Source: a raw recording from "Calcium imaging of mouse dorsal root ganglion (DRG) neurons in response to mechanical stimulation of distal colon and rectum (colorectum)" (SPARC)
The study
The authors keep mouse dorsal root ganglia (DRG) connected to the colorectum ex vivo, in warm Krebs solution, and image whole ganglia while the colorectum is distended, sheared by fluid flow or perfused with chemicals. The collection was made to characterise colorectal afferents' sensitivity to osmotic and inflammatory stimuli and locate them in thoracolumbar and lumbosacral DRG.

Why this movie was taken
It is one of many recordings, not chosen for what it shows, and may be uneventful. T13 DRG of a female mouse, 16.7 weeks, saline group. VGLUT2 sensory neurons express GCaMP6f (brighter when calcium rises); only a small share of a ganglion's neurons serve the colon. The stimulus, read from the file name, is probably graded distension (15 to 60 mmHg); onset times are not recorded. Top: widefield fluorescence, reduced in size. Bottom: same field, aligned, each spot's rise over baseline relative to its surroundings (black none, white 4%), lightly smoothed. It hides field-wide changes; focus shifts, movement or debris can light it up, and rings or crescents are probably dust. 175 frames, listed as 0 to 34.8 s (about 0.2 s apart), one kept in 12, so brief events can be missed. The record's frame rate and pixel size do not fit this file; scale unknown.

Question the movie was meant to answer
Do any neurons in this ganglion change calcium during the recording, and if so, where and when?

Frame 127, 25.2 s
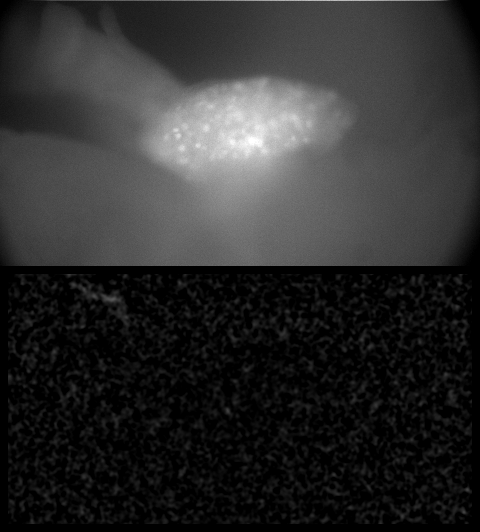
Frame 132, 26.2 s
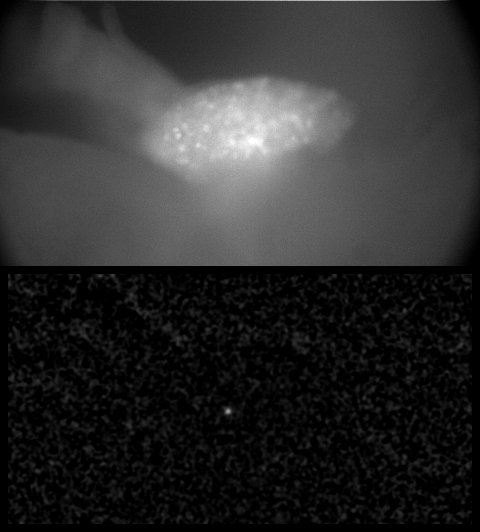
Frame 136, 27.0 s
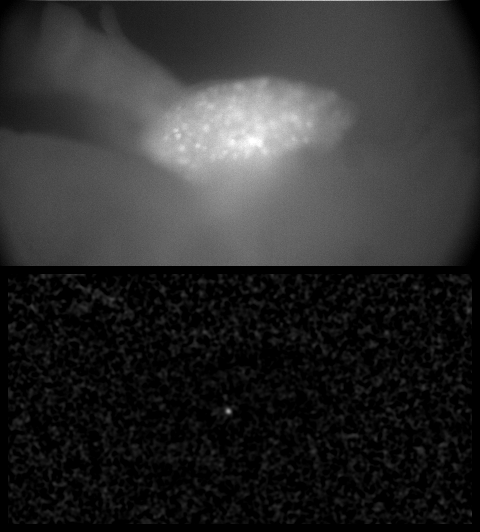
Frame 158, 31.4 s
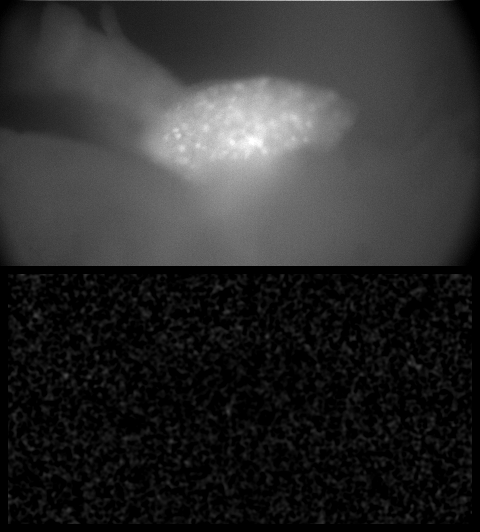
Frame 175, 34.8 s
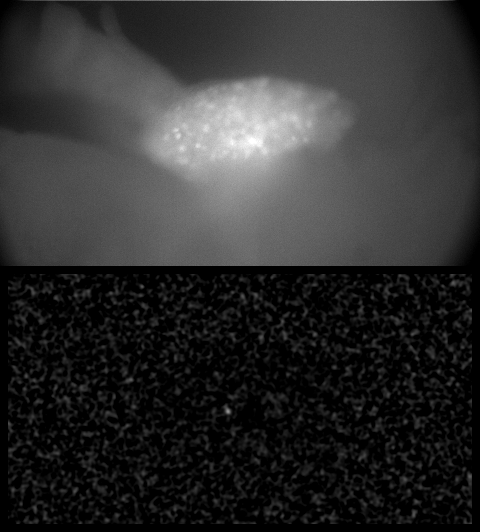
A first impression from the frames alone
One neuron holds raised calcium for nearly 10 s, winds down unevenly and then rises again with the trunk still. Seen: a compact spot grows in place from 25.2 s, reaches about 3% by 25.8-26.0 s, peaks again near 27.4 s, falls to about a quarter of peak near 31 s without clearly reaching baseline, then climbs to a similar peak near 34.4 s. No trunk motion accompanies the last rise. Known: somatic GCaMP6f in a similar DRG preparation clears in 1-2 s (PMC6513768). Inference: spikes continue at a low rate between denser periods, as in a slowly adapting afferent under changing load or an irregular spontaneous discharger. Slow calcium clearance or release from internal stores could also flatten the trough. Sustained firing in a T13 cell is worth checking because splanchnic muscular stretch afferents are described as scarce and faster adapting.

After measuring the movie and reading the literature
One sensory neuron stays active, off and on
One nerve cell in a mouse sensory ganglion brightens near the end of a single recording, dims unevenly without going fully quiet and brightens again; it had also been active at the start, and what drove it is unknown.

What drives this cell could not be tested: there is no pressure log, full-rate trace or nerve block. The observation itself holds, for one soma in one recording. The cell (x 228, y 145) rises from about 25 s, reaches 5% over its surroundings at 25.8 and 27.4 s, averages 1.8% at 30.8-33 s and returns to 5% at 34.4 s. In every epoch tested, none of 77 other bright spots and none of 686 grid positions equals it. Its centre is fixed and it is unsaturated.

Three measurements go against the first reading. The trough is about half the peak mean in the raw panel, at three ROI sizes; 'a quarter' comes from the processed panel or single low frames. The first late rise overlaps shaking of trunk and ganglion at 20.8-27.8 s, so only the last rise is free of detected motion. And the cell was active before: raised at frame 1 and weakly at 15-16 and 20-24.6 s, above all controls.

The decline does not look like simple clearance. Returning to baseline needs a 6.3-s constant, and a faster decay to a raised plateau fits better; 0.5% of 600 simulated single-exponential declines with control noise did as well. The neighbouring active cell clears in 1.4 s, and 1-2 s is published for a similar preparation. Against this, cell A's own early decay fits 2.4 s overall; even that would leave 0.6% where 1.8% is seen. I infer repeated spiking with low-rate discharge between bouts, about 75% likely. Spikes are not resolved, and store release remains possible.

No stimulus can be assigned. Two S1 distension movies show steps, the last at about 21-25.8 s, but this movie lacks their cadence. On that clock the burst would start as the strongest step ends and outlast it, which argues against plain slow adaptation and leaves after-discharge open. The cell is silent in 0-of-3 fashion elsewhere: none of three other recordings of this ganglion shows it active. Only one, a shear run, shares its focal plane; the distension run was focused elsewhere, so that silence says little. A colon-stretch label is therefore unsupported but not refuted, and the scarcity and faster adaptation of splanchnic muscular afferents does not make this cell an exception.

The source text read does not report it, though its trace figures could not be seen. The nearest paper opened, PMC11017743, already describes spontaneous calcium transients in DRG somata. What is left is one more example, ex vivo, in T13: real, ordinary in kind and of modest interest unless the full-rate file and pressure log tie it to the gut.

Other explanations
Shares are rough and add to 100% with the 45% above and 5% unassigned.
1) Slowly adapting colon stretch afferent, about 10%. FOR: main shaking starts at 20.8 s, close to the last step in two sibling S1 distension movies (about 21-25.8 s). AGAINST: the large rise begins at 25 s and lasts to the end; the siblings' 6.5-s cadence is not seen here (one kick at 5.4 s, none near 12 or 18 s); A is raised at frame 1.
2) Discharge after release of the strongest step, or with gut contraction, about 12%. FOR: timing if this movie shared the sibling clock; 1 cell in 1 of 2 S1 movies rises about 1 s after its last step. AGAINST: the clock is not verified here, and A rises slightly before 25.8 s.
3) Slow clearance or store release, about 15%. FOR: A's early decay of 2.4 s is slower than B's. AGAINST: 2.4 s would still leave only 0.64% by 31.9 s against 1.83% seen, and clearance alone gives no second peak; store release could.
4) Mechanical excitation by the shaking, about 10%. It overlaps the weak 20-24.6 s rise and the 25-27.8 s peaks. It does not cover 0-2, 14-16 or 33-35 s.
5) Motion, focus or lamp artefact, about 3%. Residual shift at most 0.12 px, fixed centre, flat controls.

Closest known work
Nearest: PMC11017743 (passages opened): spontaneous GCaMP6s transients in L4 DRG somata in vivo in inflamed mice, silenced by lidocaine; says such activity is rare in healthy individuals. Same: calcium activity in DRG somata without an identified stimulus. Differs: indicator, level, in vivo, inflamed, and a nerve block was done. Left as new: one more example, in an ex vivo T13 ganglion of a saline mouse.
PMC6513768 (opened): single-spike transients above 3%, baseline in 1-2 s, summation above 0.5 Hz. Differs: L5-S1, evoked firing.
PMC7991386 (opened): source method; includes T13; transient duration 1.31±0.19 s at 0.5 Hz, with the baseline rising above that rate. Differs: evoked responses.
PMC6288476 (passages): splanchnic muscular afferents are 10% of mechanosensitive afferents and adapt faster than pelvic ones; supports the reader's background, but this cell is not shown to be one.
PMC3791392 (passages): ongoing calcium discharge in colon spinal afferent endings under maintained stretch; endings, not somata.
PMC4983623 (passages): spontaneous discharge of gut afferent nerves.

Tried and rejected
Motion or focus artefact: at most 0.12 px residual shift, fixed centre, flat controls. Lamp flicker: 21-27 s, cancels in the soma/annulus ratio and ends before the last rise. Crosstalk from B: B flat. Duplicate frames: none. Processing: the bottom panel is smoothed in time and baseline-subtracted and does change the trough-to-peak ratio, so raw-panel values are used; those frames are reduced in size and every 12th, so out-of-focus light dilutes amplitude and brief spikes are missed, but sparse sampling does not create a multi-second plateau confined to one soma. ROI size: same ratio at 3 sizes. Sibling cadence used to date the stimulus: not matched here. 20200930 bottom-panel spots follow step movement and were not taken as cells.

